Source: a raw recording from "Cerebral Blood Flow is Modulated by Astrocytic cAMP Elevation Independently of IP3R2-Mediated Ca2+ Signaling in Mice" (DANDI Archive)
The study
The authors ask whether raising cAMP in mouse cortical astrocytes, which wrap brain vessels, changes vessel diameter, and whether this needs calcium release through IP3R2. Blue light drives bPAC, a bacterial cAMP-making enzyme expressed in astrocytes by AAV.

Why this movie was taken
It is one of several recordings of bPAC and control mice given a 25 ms blue pulse; it was not selected for what it shows. Female C57BL/6j, 10 weeks, ketamine-xylazine; somatosensory cortex from above, one-photon macroscope. Albumin-mScarlet labels plasma, so surface vessels are bright; astrocytes, cAMP and calcium are not shown. Left: fluorescence. Right: smoothed change from the first 18 s, -5% (black) to +5% (white), mid-grey none. Bright lines along both walls mean widening, dark lines narrowing, one of each movement; slow, even brightening of all vessels can be background bleaching. Clip 0-119.2 s, 150 frames, about 0.8 s apart, each averaging 4 raw frames (231-830 of 1600). The pulse is expected near 19 s, inferred from other recordings. Sideways shifts were corrected and broad brightness changes divided out. Scale not recorded.

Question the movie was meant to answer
Does the width or brightness of surface vessels change after the expected pulse and, if so, when, where and in which direction?

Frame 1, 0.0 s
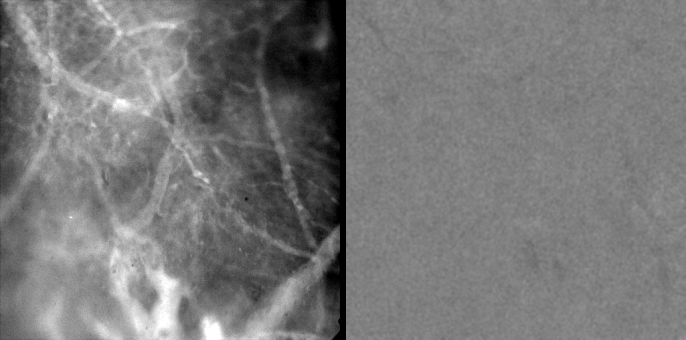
The mouse cortex is supplied by a network of pial vessels that branch over its surface and dive into the tissue, and albumin-mScarlet in the plasma reveals it here as long slender branches, fine twigs and a few broad trunks. The broad trunks are probably veins and some of the slender branches arterioles, though a plasma label alone cannot settle this. Arteriolar width is set by smooth muscle, whose tone balances contraction driven by pressure and noradrenaline against relaxing signals from endothelium, neurons and astrocytes; veins have little muscle and change more passively. Astrocytes, unseen here, wrap vessels within the cortex with endfeet and form the glial border beneath the pial ones, so they could release signals that reach the muscle. The experiment asks whether a brief burst of bPAC-made cAMP inside astrocytes is enough to shift that tone; the recording lists this animal as a bPAC mouse, though neither the enzyme nor its product is visible.

At this moment, before the expected pulse, the vessels sit at their resting calibre under ketamine-xylazine. The change map is nearly even grey, with only faint, patchy darkening and no clear paired lines along any wall, so no vessel is measurably wider or narrower than its baseline average.

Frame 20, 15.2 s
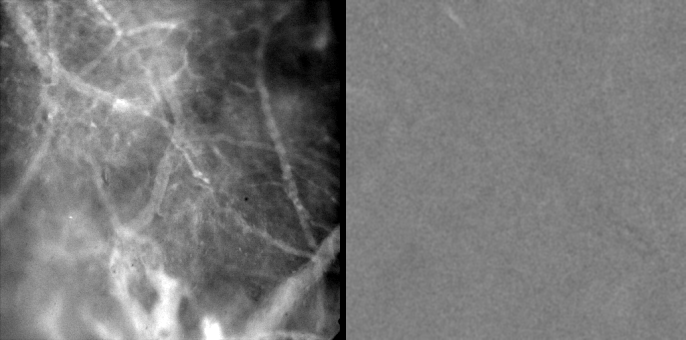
The pial network holds its resting calibre through the pre-pulse period: no vessel develops a lasting pair of lines along its walls, so smooth-muscle tone has not visibly drifted before the expected pulse.

The small departures that do appear come and go. One wall of the broad trunk, probably a vein, brightens faintly near 5 s together with part of the long straight branch that joins it, is even by 8 s and is darker near 11 s. A short stretch of the slender branch entering at the top edge is darker near 2 and 11 s, and now shows one pale streak. The tissue as a whole has not shifted sideways measurably, so fluctuating plasma and red-cell content, weak spontaneous vasomotion or local focus change are likelier than bulk movement; low-frequency haemodynamic oscillations occur in cerebral arteries of other anaesthetised mice (PMC12285523). The central vessel's plasma signal also drifts up by about 0.1% over the first 9 s, without any stimulus, and then holds. This flicker and drift set the bar for a response: a change after the pulse should outlast them and, if it is widening, follow both walls of a vessel.

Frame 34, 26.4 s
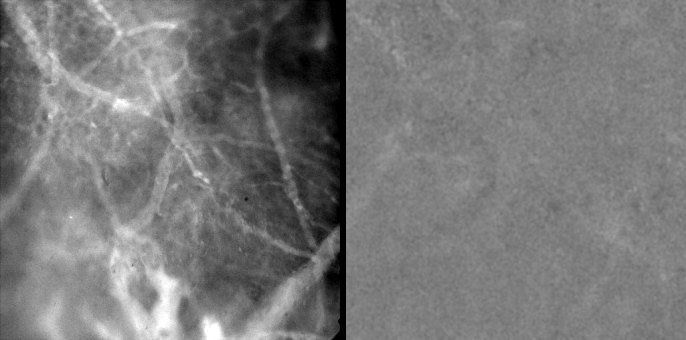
Several pial branches begin to hold slightly more plasma signal by 26.4 s, about 7 s after the expected pulse, but this is not yet a clear change in calibre. Single moments look close to baseline through 22.4 s, yet averaged along their length the central vessel and the branch descending toward the left edge already sit 0.1 to 0.2% above their pre-pulse level from about 20 s. Pale patches then appear over the upper-left branch point, that descending branch, a short top branch and the fine vessels beside the thin branch that joins the broad trunk at lower right. This last patch flickered before the pulse and is up again by 21 s, so it counts least. A tortuous fine vessel beyond the short top branch darkens at about the same time, as when red cells displace plasma.

The patches lie within or beside vessels rather than as paired lines along their walls, so early widening, more plasma in the lumen or slight defocus all remain possible. If astrocytic cAMP is acting, a lag of seconds would fit a signal that must still reach and relax smooth muscle, but that is a guess: the central vessel rose by a similar amount before the pulse, and the broad veins of a control mouse also gain about 0.1% over these seconds. The broad trunks show no clear change.

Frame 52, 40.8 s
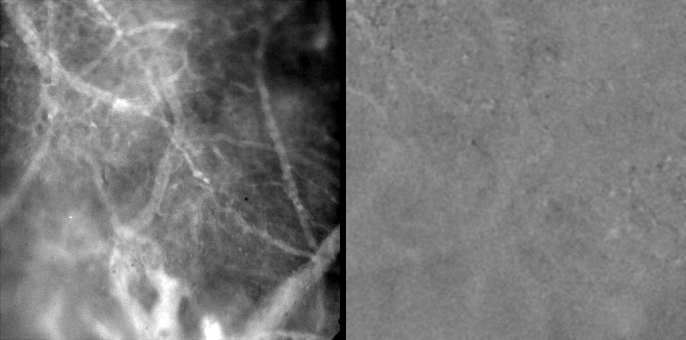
The larger pial vessels show no sustained widening or narrowing through 40.8 s, about 22 s after the expected pulse, but several keep a little extra plasma signal. The patch beside the thin joining branch is gone by 28.8 s, whereas the branch descending to the left edge stays 0.2 to 0.3% above baseline and the central vessel creeps from about 0.2 to 0.3%.

The short top branch is the nearest thing to a change in calibre. It stays pale from about 25 s, most strongly along one wall, and its profile is 3 to 5% broader from 28 s onward. Only that wall moves outward clearly, so a plasma shift, an adjoining vessel or slight tilt fits as well as muscle relaxing.

At 32 to 34 s the slender top branch, the short top branch, the long straight branch and a margin of the broad trunk brighten together, and most have settled again by 36 s. The tissue shows no measurable sideways shift, and some of these vessels fluctuated before the pulse, so spontaneous vasomotion, plasma content or brief defocus is likelier than a response. A bright spot on the straight branch (28.8 to 36.0 s, then fading) and lasting darkening among fine vessels beyond the short top branch probably reflect changing plasma and red-cell content. Fine speckle is growing among the upper-left branches.

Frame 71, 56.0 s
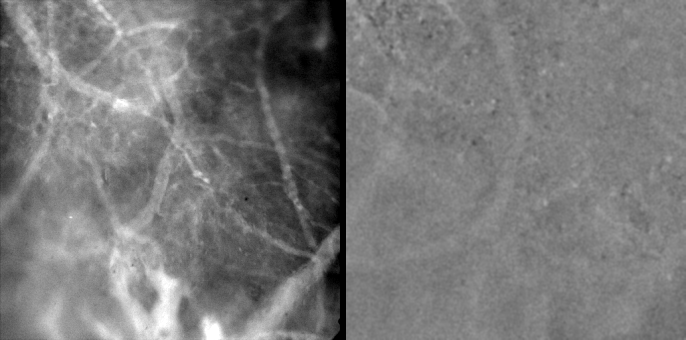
The central pial vessel and its continuation toward the lower left now hold clearly more plasma signal than at baseline. The rise has been gradual, about 0.3% at 41 s and 0.45% at 56.0 s, some 37 s after the expected pulse, and single moments show it as a pale band from about 43 s. The branch running down to the left edge stays pale, a thin curved segment that joins it grows more distinct, and the limbs of the broad looped trunk below gain about 0.25%.

The band fills the vessel's width rather than lining both walls, and the vessel's width at half height stays within about 1% of its pre-pulse value, so extra plasma contrast or a brighter-looking lumen fits better than widening. The lower-right trunk gains less and the long straight branch hardly at all, so uniform background bleaching does not explain it alone. Broad veins of a control mouse brighten in the same slow, filled manner, so astrocytic cAMP is not needed for it.

The short top branch keeps its paler wall and slightly broader profile until about 48 s, then narrows back toward baseline. A dark spot among the fine vessels below the bright beaded branch that leaves the central junction peaks near 51 s and then eases, and speckle grows around the upper-left branches, probably local flow fluctuation and slow local change respectively.

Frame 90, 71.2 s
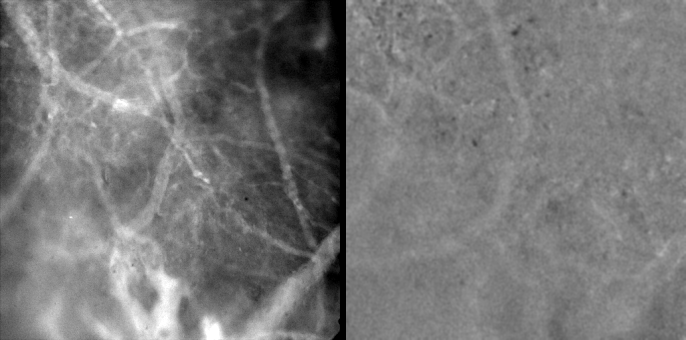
The plasma signal in the central pial vessel keeps building slowly, reaching about 0.6% by 71.2 s, some 52 s after the expected pulse, and its course can be followed from the top edge through the central junction and on toward the lower left. The branch near the left edge stays slightly pale. The gain still fills the central vessel, whose width has not changed by more than about 1%, so extra plasma contrast, gradual filling or a slow background drift fits better than smooth-muscle relaxation.

The thin curved segment near the left edge brightens more abruptly, from about 0.6 to 1.0% within a few seconds of 63 s. A step in one small vessel, shared by none of the larger ones, points to a local change in its filling or red-cell content.

The dark spot below the beaded branch returns from about 64 s and persists, which suggests fluctuating red-cell or plasma content in fine vessels. A small dark cluster near the end of the short top branch begins to darken at about 57 s and is 1% below baseline by 71.2 s, more than the very small residual tissue shift could readily produce, so local plasma loss is likelier.

The lower-right trunk has pale margins near its junction only at 71.2 s, too brief to call widening where flicker preceded the pulse.

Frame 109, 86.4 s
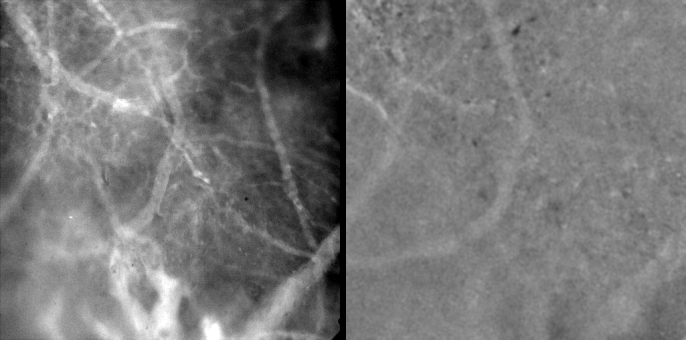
The plasma-signal gain is now shared by several pial vessels. By 86.4 s, about 67 s after the expected pulse, the central vessel is a continuous pale band, about 0.7% above baseline. The branch descending to the left edge is clearer, and the thin curved segment joining it, already bright since the previous interval, has sharpened further to become the most distinct line. The lower-right trunk steps up near 77 s and stays diffusely pale, the limbs of the looped trunk continue to rise, and a thin branch running from the central junction to the long straight branch begins to gain.

The gain fills vessel widths, and the central vessel is no wider than before. The curved segment is a single line, so it could be a small vessel filling or one edge changing. Spread to separate vessels makes a shared cause more likely, such as venous filling or static background fluorescence bleaching while flowing plasma is renewed, though the long straight branch gains only slightly and the share differs widely between vessels. Nothing ties this to astrocytic cAMP.

The dark cluster beyond the short top branch deepens into a lasting streak, nearly 2% below baseline, perhaps a fine vessel losing plasma. The dark spot below the beaded branch persists with varying strength.

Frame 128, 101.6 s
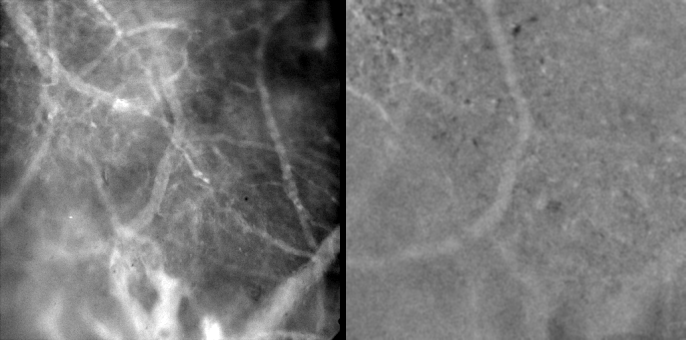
The central pial vessel keeps gaining plasma signal, and most of the vessels that rose with it hold or add to their gain. By 101.6 s, about 82 s after the expected pulse, its band is about 0.9% above baseline, the strongest and most continuous yet. The limbs of the broad looped trunk below it and the thin branch from the central junction to the long straight branch also climb steadily, and the lower-right trunk stays near 0.3%. Only the vessels at the left edge part company: the curved segment peaks near 89 s and then fluctuates at a lower level, and the branch beside it eases slightly.

A slow gain shared by broad trunks fits renewed plasma standing out against a fading background, or gradual venous filling; the fluctuating left-edge vessels need an added local cause, such as changing filling, red-cell content or slow vasomotion. The central vessel still shows no paired wall lines and no measurable change in width, so widening is not supported and astrocytic cAMP cannot be inferred.

The dark spot below the beaded branch sharpens at 99.2 s beside a pale patch, a pairing that suggests redistributed red cells and plasma or a small local shift. The dark streak beyond the short top branch stops deepening at about 91 s and holds about 2% below baseline.

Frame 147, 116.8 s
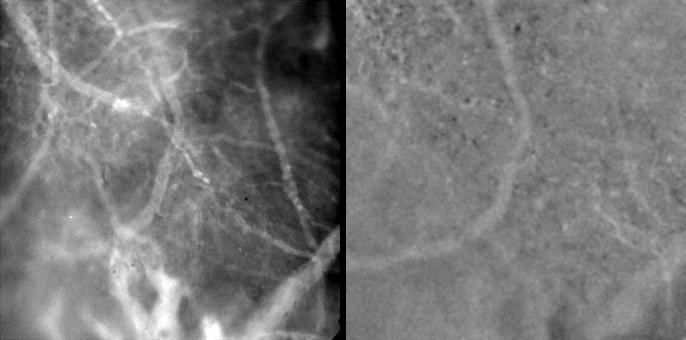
The central pial vessel adds only a little more plasma signal and then levels off. Its band climbs from about 0.9% at 101.6 s to 1.0% at 112 to 115 s and has gained nothing further by 116.8 s, about 97 s after the expected pulse, while its continuation toward the lower left rises slightly throughout. The vessel is no wider, so a sustained shift in plasma contrast or filling remains the better reading, and astrocytic cAMP cannot be inferred.

The looped trunk and the lower-right trunk hold their gains, as expected if the slow change is shared. The curved segment near the left edge weakens and recovers before fading by 116.8 s, and the branch beside it is intermittent.

From about 115 s the slender top branch, the long straight branch and the fine vessels flanking the thin branch that joins the lower-right trunk brighten together over one to two seconds. They lie far apart and are filled rather than edged light and dark, and the tissue shows no matching sideways shift, so a shared haemodynamic fluctuation or brief focus change fits better than sideways movement; similar joint flickers occurred at 32 to 34 s. The dark spot below the beaded branch fades after about 112 s, as transient plasma or red-cell redistribution would.

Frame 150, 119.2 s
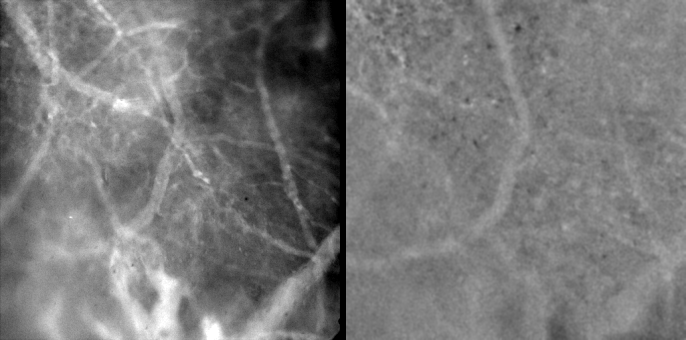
The central pial vessel ends the clip holding its plasma gain, with no further rise from 116.8 to 119.2 s, about 100 s after the expected pulse. The fine vessels beside the thin branch joining the lower-right trunk and the slender top branch lose about half of their brightening within about 3 s, while the long straight branch keeps most of its own. Such quick, partial reversal suits spontaneous vasomotion, shifting plasma content or brief defocus. The curved segment near the left edge reappears by 119.2 s, continuing its fluctuation.

Across the clip, no vessel shows a lasting pair of wall lines. The central vessel stays within about 1% of its resting width, where a 3% widening would have been measurable, so neither dilation nor constriction is demonstrated; the short top branch's one-walled broadening from about 28 to 48 s is the only candidate and did not last. The one large sustained change is the central vessel's gradual gain, above its pre-pulse level from about 20 s and about 1% by 112 s. It fills a broad vessel, probably a vein, and had begun drifting upward before the pulse. Broad veins of a control mouse recorded the same way gain about as much, so although this animal is listed as a bPAC mouse the rise cannot be credited to astrocytic cAMP, and a small effect cannot be excluded.

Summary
Pial vessels supply and drain the cortex. Smooth muscle sets arteriolar calibre, while veins change more passively; astrocytic signals could reach that muscle, but this movie shows only plasma. Before the expected pulse near 19 s, the vessels hold their resting calibre apart from brief flicker and a slight upward drift of plasma signal in the central vessel. From about 20 s this broad vessel, probably a vein, sits just above its pre-pulse level; it is visible as a band from about 43 s, gains about 0.6% by 71.2 s and 0.9% by 101.6 s, and levels off near 1% from 112 s. The gain fills its width, which stays within about 1% of rest. The looped trunk, lower-right trunk and a thin branch from the central junction gain more weakly; the branch at the left edge and its curved neighbour rise to about 89 s, then fluctuate. The short top branch is paler along one wall and 3 to 5% broader from about 28 to 48 s. Several separate slender branches brighten together at 32 to 34 s and again from 115 s, and partly reverse within seconds.

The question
The movie answers this partly. Brightness changes, mainly in the central vessel, where plasma signal rises slowly from about 20 s and persists to the end (71.2, 101.6 and 119.2 s). Width does not change measurably in the central vessel, the long straight branch or the lower-right trunk, where 3% would have shown. The short top branch's brief broadening involves mainly one wall, so dilation is not established. This is listed as a bPAC mouse, but the central rise began before the pulse, and broad veins of a control mouse recorded the same way gain about 1% too. The rise therefore cannot be attributed to astrocytic cAMP; with the pulse time inferred, a small effect cannot be excluded.

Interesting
1. The central vessel's contrast over its surroundings rises by about 23%, against about 4% in the lower-right trunk and straight branch. Flowing plasma renewed against a bleaching haze, or venous filling, may act unequally by place and depth. I am confident of the inequality, but not of its cause. Line scans of diameter and flow at several depths, with and without a pulse, would test this.

2. Fine vessels below the beaded branch darken repeatedly, near 51 s and from 64 s, before fading after about 112 s. Red cells may intermittently displace plasma. Confidence is low to moderate; two-photon imaging of red-cell flux beside a static tissue marker would test it.

3. A dark cluster beyond the short top branch deepens from about 57 to 91 s, to 2% below baseline, and persists to 119.2 s. The measured tissue shift is too small to explain it readily, so a stalled microvessel is one possibility. Confidence is low; high-speed imaging could show whether red cells stop there, and a second plasma dye whether it is perfused.

